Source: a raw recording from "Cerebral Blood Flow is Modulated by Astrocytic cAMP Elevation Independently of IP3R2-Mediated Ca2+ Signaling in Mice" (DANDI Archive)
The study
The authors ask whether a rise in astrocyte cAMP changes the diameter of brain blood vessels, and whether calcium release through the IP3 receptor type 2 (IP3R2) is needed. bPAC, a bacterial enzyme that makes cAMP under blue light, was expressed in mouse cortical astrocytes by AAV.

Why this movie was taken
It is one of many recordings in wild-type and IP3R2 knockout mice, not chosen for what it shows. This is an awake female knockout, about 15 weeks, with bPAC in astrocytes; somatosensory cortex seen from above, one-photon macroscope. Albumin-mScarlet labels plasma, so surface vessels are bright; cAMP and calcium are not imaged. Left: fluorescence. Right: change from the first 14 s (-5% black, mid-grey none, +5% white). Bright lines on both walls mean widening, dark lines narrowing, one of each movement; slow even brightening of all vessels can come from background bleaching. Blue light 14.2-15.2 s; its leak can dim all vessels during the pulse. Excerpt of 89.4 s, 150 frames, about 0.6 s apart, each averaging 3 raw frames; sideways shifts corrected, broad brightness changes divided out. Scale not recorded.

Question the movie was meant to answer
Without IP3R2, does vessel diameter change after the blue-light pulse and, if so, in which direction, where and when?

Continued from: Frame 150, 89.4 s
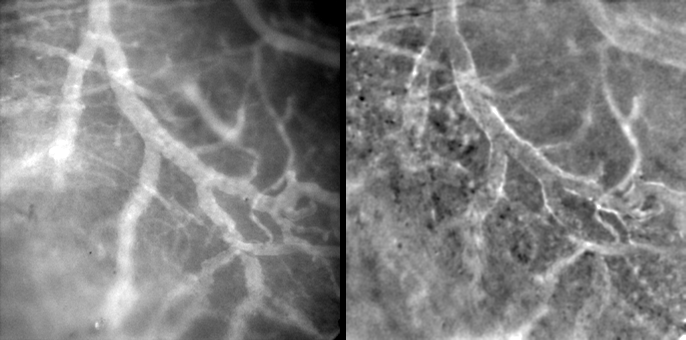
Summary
Surface arterioles set their diameter through smooth-muscle tone, and wide venules mostly fill passively. Astrocyte endfeet on penetrating vessels can influence that tone; here bPAC should raise astrocyte cAMP, while IP3R2, a main route for astrocyte calcium release, is absent.

Before the pulse, thin vessels already gained and lost plasma signal in a fixed pattern (12.0 s). The pattern recurred at 18.6 s, and through 34.2 s no vessel widened beyond its scatter. From about 31 s, the long thin vessel beyond the fork, probably an arteriole, swung up and down roughly every 6–15 s with little change in width, as vasomotion or red-cell exchange would do.

A slower widening grew beneath these swings. The descending branch was 3–4% wider by about 50 s and the trunk, probably a venule, about 4% wider by 60 s. From 78 s the change became clear: the long vessel rose to 89% above its baseline signal and about 11–13% in width, followed by the trunk and descending branch (10–11%) and the far-corner vessel (about 7%). The widening eased after 87 s but had not ended at 89.4 s. The forked vessel did not take part.

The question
The movie answers this partly. There is no clear prompt diameter change: from 15 to 34 s the trunk and descending branch stay on average within about 1.5% of baseline, and no constriction is convincing. One wall of the upper trunk brightens slowly from 19 s, but without a measurable width change. The later direction is widening, hinted at from 45–60 s and clear from 78 s, 63 s after the pulse, in the trunk, its descending branch, the far-corner vessel and the long thin vessel.

The cause stays open. Astrocyte cAMP was not imaged. In neurons, bPAC-driven cAMP signals halve in about 10 s (PMC8522238), so a direct effect first becoming clear after a minute would need slow steps downstream. Arousal and vasomotion are at least as likely: resting arterioles in awake mice vary by about 17% peak to peak (PMC7758068). Repeated tissue movement adds uncertainty to the size. One recording without a light-only or matched wild-type comparison cannot show whether IP3R2 is needed.

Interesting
First, the thin vessels by the trunk's top and the arcs near the fork brighten while the track crossing the trunk darkens, at 12.0, 18.6, 44, 60.6, 74.4 and about 85 s. Because the first episode precedes the light, the pulse did not create the pattern. It could be red-cell and plasma exchange or a repeated small movement. My confidence is high that it recurs, low on cause. Labelled red cells and body tracking would test it.

Second, plasma-rich boluses cross the trunk's lower junction at 42.0, 66.0, 69.6 and 80.4 s, and one reaches it along a thin tributary at 44.4 s. They come from different feeders, and those that can be followed leave along one side branch, as in a venous confluence. Uneven red-cell delivery could explain them. My confidence is moderate; fast two-photon line scans of labelled red cells would test it.

Third, in the late widening the long thin vessel leads the trunk by about 3 s. This fits arterioles relaxing first and venules filling behind them, although the strong line on the trunk's fork-facing wall could be an arteriole running alongside. My confidence is moderate. An arteriole-specific dye and repeated trials with and without light would separate these.

